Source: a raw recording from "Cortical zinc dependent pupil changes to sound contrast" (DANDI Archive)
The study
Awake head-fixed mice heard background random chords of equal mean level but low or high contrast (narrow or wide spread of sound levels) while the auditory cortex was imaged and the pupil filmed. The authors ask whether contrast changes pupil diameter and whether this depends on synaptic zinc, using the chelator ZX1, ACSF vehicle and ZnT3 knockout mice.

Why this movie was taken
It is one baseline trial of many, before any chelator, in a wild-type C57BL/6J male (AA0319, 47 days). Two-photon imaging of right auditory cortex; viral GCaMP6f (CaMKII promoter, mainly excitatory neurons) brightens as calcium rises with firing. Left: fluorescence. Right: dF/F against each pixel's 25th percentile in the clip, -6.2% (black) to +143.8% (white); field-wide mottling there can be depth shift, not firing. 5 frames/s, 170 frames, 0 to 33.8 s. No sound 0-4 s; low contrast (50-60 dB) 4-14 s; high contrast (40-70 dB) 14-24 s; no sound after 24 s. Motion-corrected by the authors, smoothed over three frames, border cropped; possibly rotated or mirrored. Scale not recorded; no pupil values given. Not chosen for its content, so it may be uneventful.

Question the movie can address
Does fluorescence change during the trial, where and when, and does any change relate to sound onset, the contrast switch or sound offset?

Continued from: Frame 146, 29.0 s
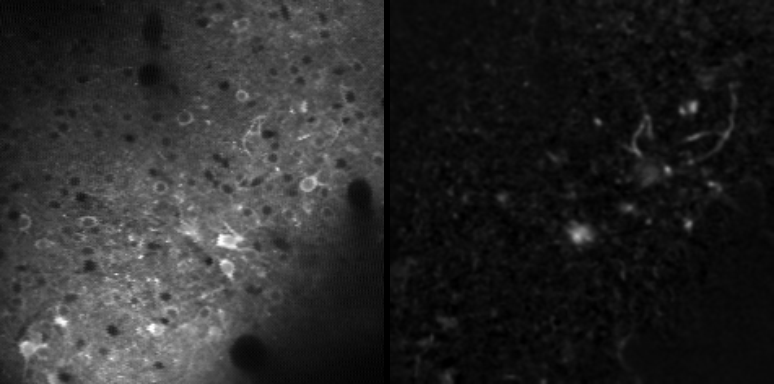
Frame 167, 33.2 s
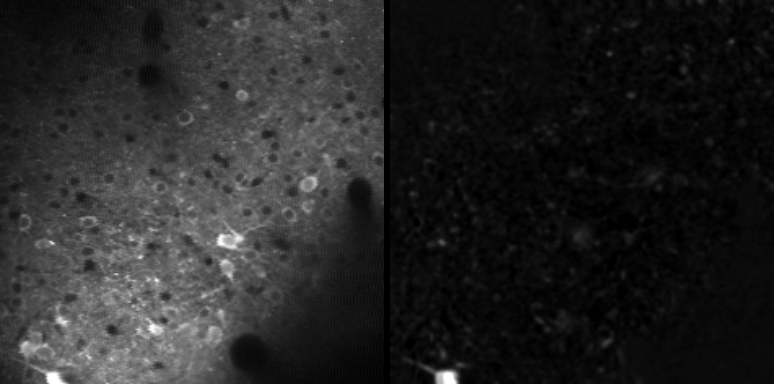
Cortical activity passes through several sets of neurons and then mostly subsides, more than 9 s after sound ended. The curved dendrites below the offset cluster persist to 29.6 s and are gone by 30.4 s, while the diffuse soma beside them peaks and then fades slowly. That order favours calcium entry into an out-of-focus cell over the depth shift I weighed at 29.0 s.

The fuzzy soma left of the very bright cell dims to 29.6 s, then rebrightens to a peak at 30.0 s as a large arbor beside the lower vessel and branches nearby light with it, probably from renewed spiking. Part of that arbor lights again near 30.8 s while the soma's decline pauses, after which both fade. The compact cell rises once more at 31.2 s.

A neuron at the lower edge, faint at 30.4 s, is intensely lit by 30.8 s in soma and a thick dendrite, fires again by 32.2-32.4 s, and by 33.2 s has lost most of its dendritic signal while the soma stays near the top of the scale. Around 31.6-32.2 s, scattered dendritic segments across the lower field light together, then disappear by 33.2 s, suggesting brief shared input. Without chords, recurrent drive or arousal could cause this.

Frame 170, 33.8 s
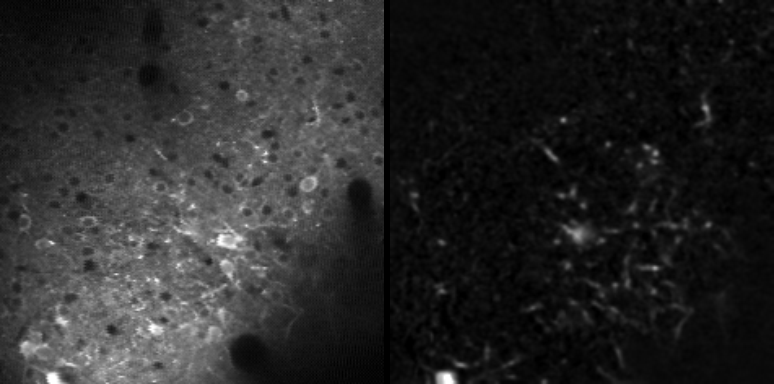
The excitatory network starts another shared burst nearly 10 s after the sound ended, so the subsiding I noted at 33.2 s was only a pause. At 33.4 s a few fine processes rise faintly. By 33.6 s scattered dendritic segments between the very bright cell and the right-hand vessel, and others in the upper right, appear almost together, and they are still strengthening when the clip ends. The fuzzy soma left of the very bright cell reloads, and the surrounding pattern largely repeats that of 28.2 s, so much the same arbor is firing again. The lower-edge neuron loses its dendritic signal and keeps a bright soma.

Widespread synaptic input or back-propagating spikes could drive this. However, the very bright cell's process weakens and one upper ring becomes incomplete, so a depth shift, perhaps from movement, may contribute.

Overall, the contrast switch coincided with the largest and most uniform rise of the trial, which fits a brief network response, whereas sound onset drew none and the firing around offset involved cells that also fired without it. One trial cannot confirm the link or test zinc's role.

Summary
Excitatory neurons in auditory cortex take thalamic and recurrent input. Their spikes, and sometimes local dendritic events, let in calcium that GCaMP6f reports. Here activity was sparse: small, changing sets of neurons fired for about one to a few seconds while most somata stayed quiet, and several cells and arbors fired more than once.

Before sound, dendrites near the very bright cell (0.8 s), a lower-left cell (2.0 s) and a compact upper-right cell (2.0-3.6 s) were active. During low contrast, several separated neurons fired near 8.6 s. At the switch, a lower-left group and the neuropil of the whole field rose together (14.0-14.4 s), with a smaller field-wide rise at 15.6 s. In high contrast, a neuron beside the lower vessel (15.6 s), a lower-left neuron (18.0 s), a left-side ring (19.8 s) and the upper-right neuron (21.0-23.4 s) followed. A neuron below the very bright cell began firing at sound offset (24.0 s), then an upper-right cluster (24.2-24.8 s). Dendritic waves near 26.6 and 27.8-28.4 s, an arbor by the lower vessel at 30.0 s, a lower-edge neuron from 30.8 s and a final dendritic burst at 33.6-33.8 s came in silence.

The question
Fluorescence clearly changes, so the movie answers when and where; it answers the link to sound only partly. Sound onset drew no population-wide rise: only forked dendrites and a spot brightened within about 0.2 s, and that spot had also risen before sound. The switch to high contrast is the best candidate for a sound-linked change. Median dF/F went from about 4% at 13.8 s to 14% at 14.2 s, the largest rise of the trial, with all tissue brightening and vessels hardly changing. It had ended by 14.8 s, so high contrast did not sustain it. Single trials from two other mice with the same low-to-high order also brightened across the field at the switch, while three with the reverse order changed little; these are few trials. Around offset, one neuron began firing at 24.0 s and a cluster followed, but the strongest cell of that cluster had fired just as strongly in silence at 2-4 s. Clusters also arose mid-sound (8.6 s) and deep in silence (27.8 and 33.8 s). One trial, without pupil or movement data, cannot separate stimulus from coincidence or arousal, or test zinc.

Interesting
First, dendrites dimmed before somata in the upper-right, branched, vessel-side and lower-left neurons (9.0, 14.6, 16.0, 19.8, 23.8 s). Thin branches probably clear calcium faster because they have more membrane per volume; slower somatic kinetics are reported in V1 layer 5 neurons (PMC6974354). I am confident of the order, less of the cause; continued somatic spiking could contribute. Faster imaging with simultaneous somatic recording would test it.

Second, scattered dendritic segments lit together with few bright somata (26.6, 31.8, 33.8 s). They could be local dendritic spikes from shared input, or back-propagating spikes from somata outside the plane. Confidence is low to moderate, since small depth shifts may contribute. Volumetric imaging of sparsely labelled cells with a static red marker, then NMDA-receptor blockade, could separate these.

Third, the same structures were reused. The compact cell fired at 2.0-3.6 and again at 24.2-27.2 s, the upper-right neuron from 8.6 and 21.0 s, left-edge branches at 8.6, 11.6 and 26.6-27.4 s, curved dendrites at 26.6 and 29.4 s, and the arbor around the fuzzy soma at 28.2, 30.0 and 33.8 s. I am confident of the recurrence. It may mean a few excitable or strongly connected cells dominate ongoing activity, and it warns against reading one well-timed burst as a response. Repeated trials compared with silent ones would show which cells follow the sound.

